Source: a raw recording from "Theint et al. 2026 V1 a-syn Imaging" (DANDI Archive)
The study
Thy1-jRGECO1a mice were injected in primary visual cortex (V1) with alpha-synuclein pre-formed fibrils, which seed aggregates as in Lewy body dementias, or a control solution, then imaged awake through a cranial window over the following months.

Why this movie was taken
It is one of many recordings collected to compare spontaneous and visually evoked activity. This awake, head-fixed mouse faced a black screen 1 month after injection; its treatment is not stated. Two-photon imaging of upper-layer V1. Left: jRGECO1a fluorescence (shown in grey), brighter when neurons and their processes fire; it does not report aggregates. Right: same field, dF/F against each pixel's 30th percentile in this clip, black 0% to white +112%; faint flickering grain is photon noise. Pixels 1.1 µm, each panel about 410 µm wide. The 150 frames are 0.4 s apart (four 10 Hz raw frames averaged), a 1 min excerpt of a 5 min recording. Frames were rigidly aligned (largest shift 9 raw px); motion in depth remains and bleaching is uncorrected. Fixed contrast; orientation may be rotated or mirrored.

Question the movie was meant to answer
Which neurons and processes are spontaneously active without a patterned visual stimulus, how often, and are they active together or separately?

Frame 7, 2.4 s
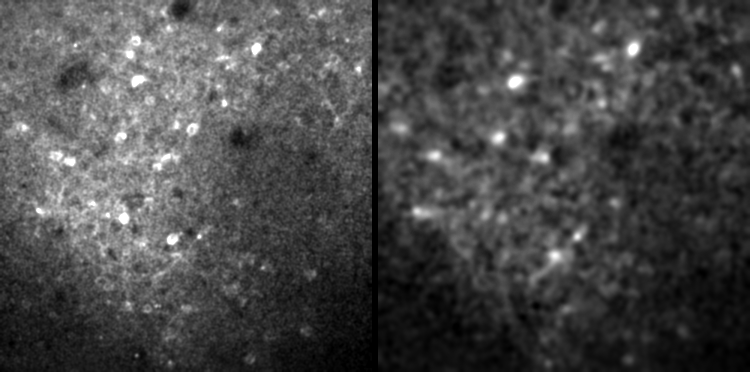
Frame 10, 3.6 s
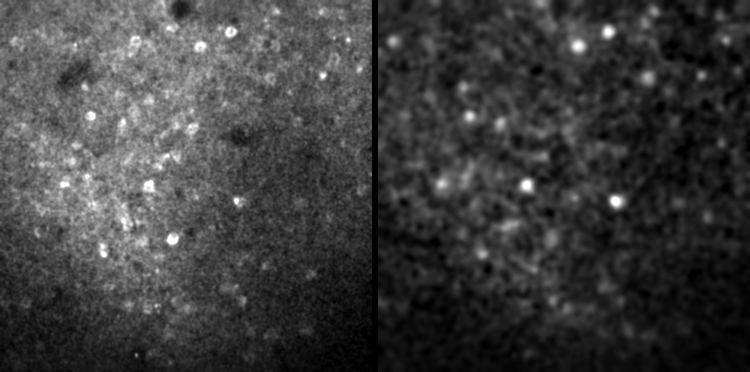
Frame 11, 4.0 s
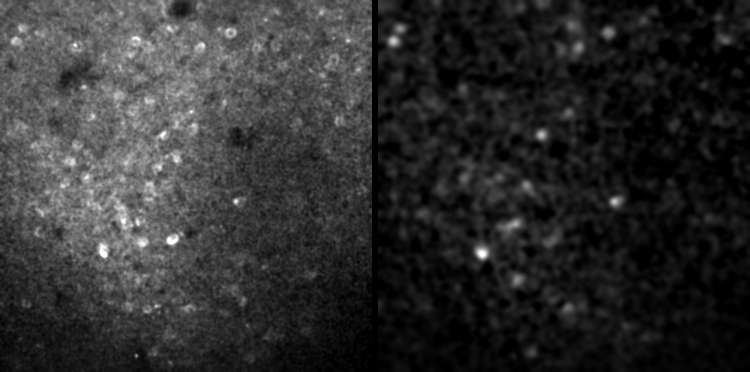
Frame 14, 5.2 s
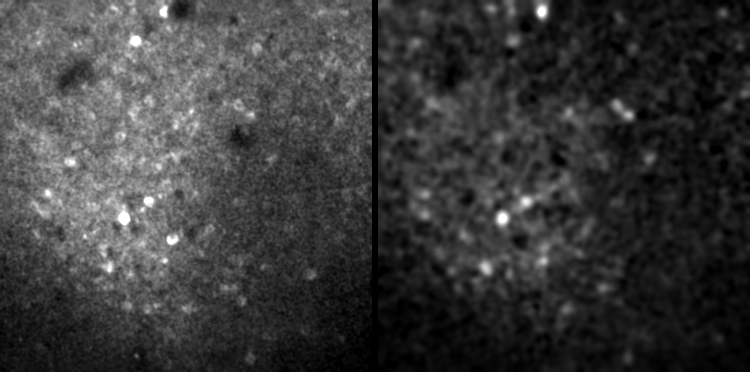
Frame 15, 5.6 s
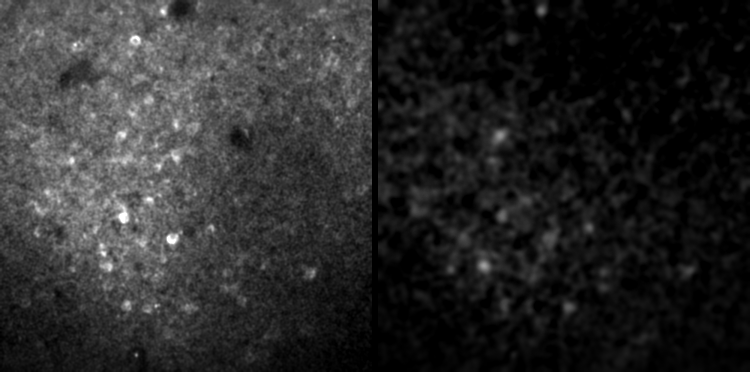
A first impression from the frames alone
Adjacent sources appear in opposite network states. An elongated source recurs at 2.4, 15.2, 16.4-16.8, 18.4 and 23.6 s, almost always during shared rises. A source about 10-12 µm away is seen at 5.6-7.2, 40.8 and 57.6 s, when neuropil is low. Two neighbours could differ in coupling to shared input: in other V1 work, adjacent neurons range from population-coupled 'choristers' to independent 'soloists'. Alternatively, both may be one oblique neuron, its dendrite seen when tissue shifts during rises and its soma at rest. The elongated shape favours this alternative, although other cells keep their positions in the same frames.

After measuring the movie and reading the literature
Neighbouring signals differ in joining shared activity
Of two small calcium sources 12-15 µm apart in a mouse's visual cortex, one flashed in 5 of 6 brightenings of the whole field and the other mostly fired once, just after one, which is ordinary variety between neighbours and not shown to be opposition.

What could not be tested comes first: there is no z-stack, no behaviour record and only one of five minutes, so which cells these are, and what drives the shared rises, is unknown.

In the first 25 s of this awake, unstimulated recording the whole field brightens repeatedly, then falls quiet. Two small sources lie right of a bright soma. A, a compact spot with an oblique tail, lights in 5 of 6 detected rises and never outside them (9 of 9 frames in the field's top tenth). Its coupling is at the 99th percentile of 168 active sources. B, an oval soma-like body 12-15 µm away, has three episodes, none in a rise, and only one is strong. The split survives every neuropil weight tried.

"Opposite" goes too far. Shifting B's timing at random gives equal avoidance about one time in four, and A and B are uncorrelated. B's burst begins in the frame after a rise, and its correlation with the field changes sign with the neuropil weight. B is best called weakly coupled.

The reader's alternative was one slanted neuron whose dendrite appears when tissue moves. B's contrast is 48 in A events, 45 in rises without A and 48 in quiet frames, so B does not clearly leave focus. A is visible at rest. B's burst adds about 150 counts to B and 5 to A. Measurements on the other side are small: B's far edge dims from 46 to 35, within one frame SD, much as in rises without A (39); the local profile allows about 10% spread into A; and image similarity falls in all rises. Two sources are favoured, two neurons inferred.

Processing could have shaped part of this. The right panel's 2.8 px smoothing exaggerates A's elongation, but spot and tail are in the left panel. Averaging four raw frames hides order within 0.4 s. Rigid alignment leaves depth motion. The one-minute excerpt holds every large rise in its first 25 s and one strong B burst, so it could by itself produce apparent opposition.

The pair is not unusual. Neighbours from opposite tails of coupling number 3 of 95 here and 8 of 575 in five other movies, about the rate for distant pairs. The pair itself was not found again. The source preprint could not be opened, and treatment is unstated, so nothing follows about alpha-synuclein. Intermixed coupled and uncoupled cells in mouse V1 are already described (PMC6557841). This adds one ordinary example, with evidence against the motion explanation.

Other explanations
1. One oblique neuron, soma at rest and dendrite when tissue shifts (about 8%). For: A's tail, the slight dimming of B's far side, and lower anatomy similarity during rises generally. Against: B's whole-mask contrast is unchanged (48, 45, 48) and A does not follow B's burst. Anatomy similarity (0.785 against 0.780) and the beside-A gap (0.63 against 0.65) match in A frames and rises without A. The decisive z-stack cannot be run. The similarity measure does fall in frame 48 (0.731), where A is off, but no frame with a known axial shift exists to calibrate it.
2. A brightens from a small axial shift without calcium change (about 6%). Small structures are sensitive to this (PMC7318612). A is visible at rest and the same anatomy tests are negative, but a micrometre-scale or local shift is not excluded.
3. Neuropil leak into A (about 1%). A exceeds its surround by 160 counts in events and 56 in rises without A; 9/9 frames remain in rises at every neuropil weight from 0.6 to 1.5.
4. B actively suppressed by the shared state (about 5%). p 0.15-0.25; its burst begins right after a rise.
5. Fibril pathology. Not testable.

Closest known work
- PMC6557841 (opened, passages), the nearest: two-photon imaging of mouse V1 superficial layers. Skewed correlations among pyramidal cells, no apparent fine-scale clustering ('salt and pepper'), network-uncoupled soloists including an SST subtype. Same: coupled and uncoupled cells intermixed in V1. Differs: known cell types, many cells, other indicators. What is left as new here: nothing in principle, only one further example pair.
- PMC7318612 (opened, passages): axial motion during running in mouse V1 changes brightness of boutons and much less that of somata. Same: the artefact rival. Differs: boutons, with a reference volume.
- PMC13171287 (abstract start only): choristers and soloists in macaque V1/V4, with local state fluctuations.
- PMC7224697 (abstract start only): population coupling and plasticity.
- PMC5030095 (abstract start only): cell-type-dependent running modulation in mouse V1, including darkness.
- PMC4449271, which I recalled as the original chorister/soloist paper, was not in the collection.

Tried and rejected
- Motion as cause: anatomy similarity, dark features, residual shift (at most 0.4 px whole-field), gap contrast and B's contrast did not separate A frames from rises without A; B's far side 35, 39, 46 in A events, rises and quiet.
- Neuropil weight 0-1.5: frame sets hold, but B's correlation changes sign.
- A-B anticorrelation: r 0.03.
- Excess of opposite neighbours over distant pairs: main 3.2% against 2.1%, others 0-1.8% against about 2%.
- Same field in the other mouse-329 movies: no match.
- First shift script failed on a library argument; rerun in a check.

